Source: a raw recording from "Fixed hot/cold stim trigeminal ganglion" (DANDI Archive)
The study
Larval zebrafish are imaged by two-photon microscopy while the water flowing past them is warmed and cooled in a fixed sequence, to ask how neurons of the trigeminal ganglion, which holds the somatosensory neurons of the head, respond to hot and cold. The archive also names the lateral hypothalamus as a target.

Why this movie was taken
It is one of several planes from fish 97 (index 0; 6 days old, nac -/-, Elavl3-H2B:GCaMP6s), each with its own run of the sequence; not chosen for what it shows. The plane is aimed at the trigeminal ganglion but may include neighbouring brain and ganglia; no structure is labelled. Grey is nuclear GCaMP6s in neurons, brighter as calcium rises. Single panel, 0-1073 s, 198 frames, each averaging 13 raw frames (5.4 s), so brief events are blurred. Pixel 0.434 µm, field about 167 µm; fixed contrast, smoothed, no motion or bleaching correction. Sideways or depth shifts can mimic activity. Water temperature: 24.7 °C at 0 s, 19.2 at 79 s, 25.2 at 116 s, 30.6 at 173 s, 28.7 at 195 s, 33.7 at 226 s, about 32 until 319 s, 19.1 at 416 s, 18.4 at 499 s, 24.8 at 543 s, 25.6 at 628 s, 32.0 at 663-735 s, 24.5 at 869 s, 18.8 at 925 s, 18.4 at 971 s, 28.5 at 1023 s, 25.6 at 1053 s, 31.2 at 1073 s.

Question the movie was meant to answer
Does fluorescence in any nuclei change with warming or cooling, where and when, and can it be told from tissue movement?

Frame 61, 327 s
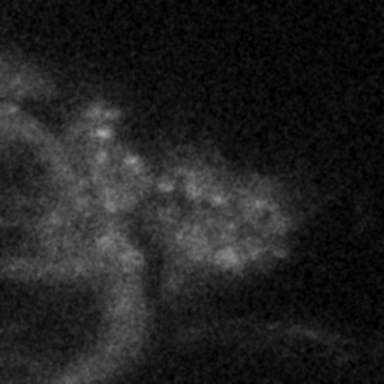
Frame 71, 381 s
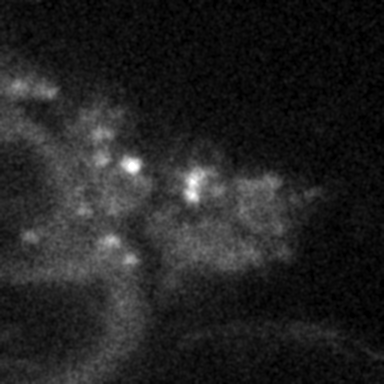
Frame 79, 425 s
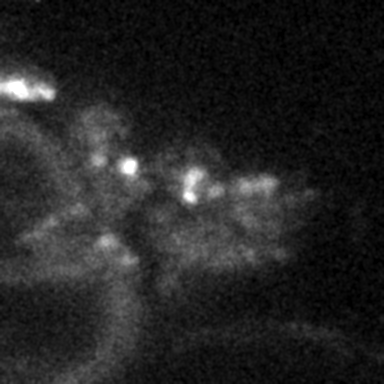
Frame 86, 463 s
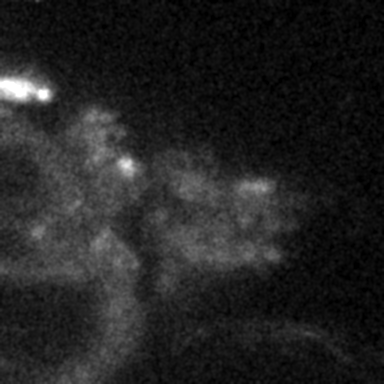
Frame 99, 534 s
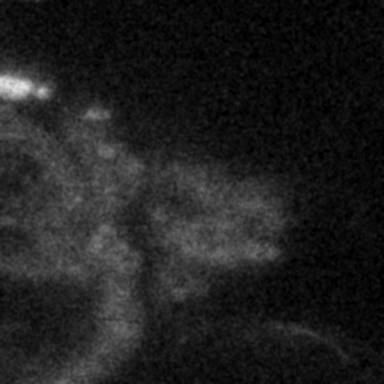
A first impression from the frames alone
Putative trigeminal cells appear to follow falling temperature from about 30 °C down to 19 °C, then adapt, pause and re-engage. Seen: the same two or three nuclei are bright at 332-425 s while water falls from about 32 °C. They are little above background at 458-463 s although the water stays near 19 °C. They return at 757-822 s, weaken by 855 s when cooling nearly stops around 25 °C, and are strongly bright at 910-915 s when the fall quickens. Nearby cluster tissue stays dim throughout. Inference: one cell set signals the rate of cooling across more than 10 °C, which a fixed cold threshold cannot explain. The molecular basis is open because fish lack TRPM8, the main mammalian cold channel.

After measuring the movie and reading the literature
Fish sensory cells signal fresh cooling, not coldness
In a larval zebrafish, some cells beside and within the putative facial sensory ganglion light up while the water is getting colder and go quiet within about a minute once it stays cold, and they respond little to a short cooling that follows a cold spell.

What is missing comes first: cause, cell identity and mechanism are untested, because no independent ramps, volume imaging or calcium-insensitive label exist here.

Two or three nuclei across the cleft from the brain, probably trigeminal by position, do what the first reader saw. They brighten several-fold as water falls from 32 to 19 °C, fade to about a tenth of peak while it stays near 18.4 °C, return in the slow fall after 735 s, weaken when cooling slows near 25 °C, and flare when it quickens after 869 s. The reader missed the first cooling at 49-92 s, and neighbouring tissue is not always dim. The nuclei also differ in timing.

Selecting cells only for responding to two falls, 85 regions in four planes of this fish qualify. 38 stay active in the cold; 45 are phasic after movement-dominated ones are dropped, and 37 of these also respond in the third ramp. Adjacent planes may share cells. One cleft spot in plane 1 stays bright in the cold, against the pattern.

Movement is the serious worry: the field slips 3.4 pixels just as the cells fade, and texture changes at the peaks. But shift explains under a fifth of either trace, the cells are bright at 770-810 s with normal texture, and other planes fade with different shifts. The movie is a single plane, not a projection. Averaging 13 frames cannot create responses lasting 60-100 s, though it hides firing detail; smoothing can merge neighbours and saturation clips some peaks.

A fixed threshold fails for the pair, while fitting a tonic cold group in the same frames. The proposed rate code is only partly right. Two coolings at similar rates, near 190 and 1045 s, evoke little. Held out, they are better predicted by a drop below a slowly updating reference than by pure rate in 35 of 36 regions. Against this, cross-validation favours rate for the lower nucleus (0.71 against 0.36), the in-sample advantage holds in only 27 of 36, and a minimum-fall rule, also better than pure rate, loses to the sliding reference in only 28 of 36. History dependence is well supported; its form is not settled.

Other fish are weak support: 4 of 10 and 10 of 25 responders pass, but movement pervades fish 59 and fish 49 responses are weak.

The record states no result. Adapting dynamic responses are classical for mammalian cold endings (PMC4591370), and relative coding of cooling is known in mouse. What remains is the larval zebrafish case at slow ramps, and a paper I could not open may already cover it.

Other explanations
1. Movement or focus (about 6% as main cause). For: the field slips 3.4 px at 395-500 s as the cells fade, and static texture matches the plane less at 400-420 s (0.78) and 922-935 s (0.81) than at 465-500 s (0.93), so some displacement accompanies the peaks. Against: linear plus quadratic shift explains 15% and 19% of C_low and C_up, rising to 70% and 68% with rate; at 770-810 s texture is 0.93 with cells bright; in plane 1 the horizontal slip is 0.9 px with similar fading in 4 of 5 cells. Axial movement was only proxied, ambiguously.

2. Minimum size of fall (about 3 °C or more) with a rate response (about 35%). For: beats pure rate in 36 of 36 ROIs held out. Against: loses to the sliding reference in 28 of 36 held out; at a matched 2.6 °C fall the pair already responds at 1.5-3.3 dF/F in ramps 2 and 3 but 0.40 in the late cooling.

3. Pure rate, as first proposed (about 12%). For: good fit in the large falls, CV 0.71 for C_low. Against: held-out coolings, 35 of 36.

4. Fixed cold threshold (2% for the pair). Against: responses begin near 30 °C and end at 18.4 °C. It does fit the separate tonic group.

5. Rate only below a temperature limit (about 4% for the pair). Fits neighbour N218 best (in-sample 0.55, limit 21.5 °C); loses to leaky held out in 34 of 36 wide-range ROIs.

6. Flow or mechanical change, or anterior lateral-line cells (7%). Against: responses grade over 60-100 s ramps. Not excluded, as flow was not available.

7. Temperature effect on GCaMP brightness (1%). Against: adjacent quiet tissue hardly changes.

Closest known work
PMC4591370 (opened, passages read), the nearest: mouse corneal cold nerve endings fire more as temperature falls, fall silent on rewarming and adapt at constant temperature; modelled by TRPM8 desensitisation with dependence on ramp speed and adaptation state. Same: cooling burst, adaptation, history dependence. Differs: mammal, spikes, TRPM8, resting activity. Left as new: the same type of response in larval zebrafish, at slow rates (0.1-0.15 °C/s).

PMC9946826 (opened, passages read): mouse cortical transient cool cells not driven by slow onsets; cooling coded as change relative to adapted temperature, with the same attributed to afferents. Differs: cortex, mammal, ramps of about 1 °C/s or faster.

PMC4851551 (opening of abstract only): Drosophila larval cool cells respond to cooling.

PMC7468449 (opened for fish/dynamic/adaptation): cold-channel review; no fish passage found.

Lead from memory, untested: the 2018 larval zebrafish heat-circuit study of Haesemeyer and colleagues, with trigeminal ON and OFF temperature cells, which could remove much of the novelty. A guessed id was not in the open collection. That fish lack TRPM8 was not verified here.

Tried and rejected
- Movement as sole cause: rejected by shift regression, other planes, and texture at 770-810 s. The axial proxy was ambiguous in direction.
- Fixed threshold for the pair: rejected, with a tonic cold group as positive control. A first control position (20,113) missed the group and was uninformative.
- Pure rate: fails on held-out short coolings in 35 of 36 ROIs.
- Minimum-fall rule: tested, not rejected.
- My first 15-cell comparison used cells picked for fitting cooling; replaced by the response-selected count in a check.
- Fish 59 as a clean replicate: rejected because of movement.
- A guessed zebrafish paper id failed.

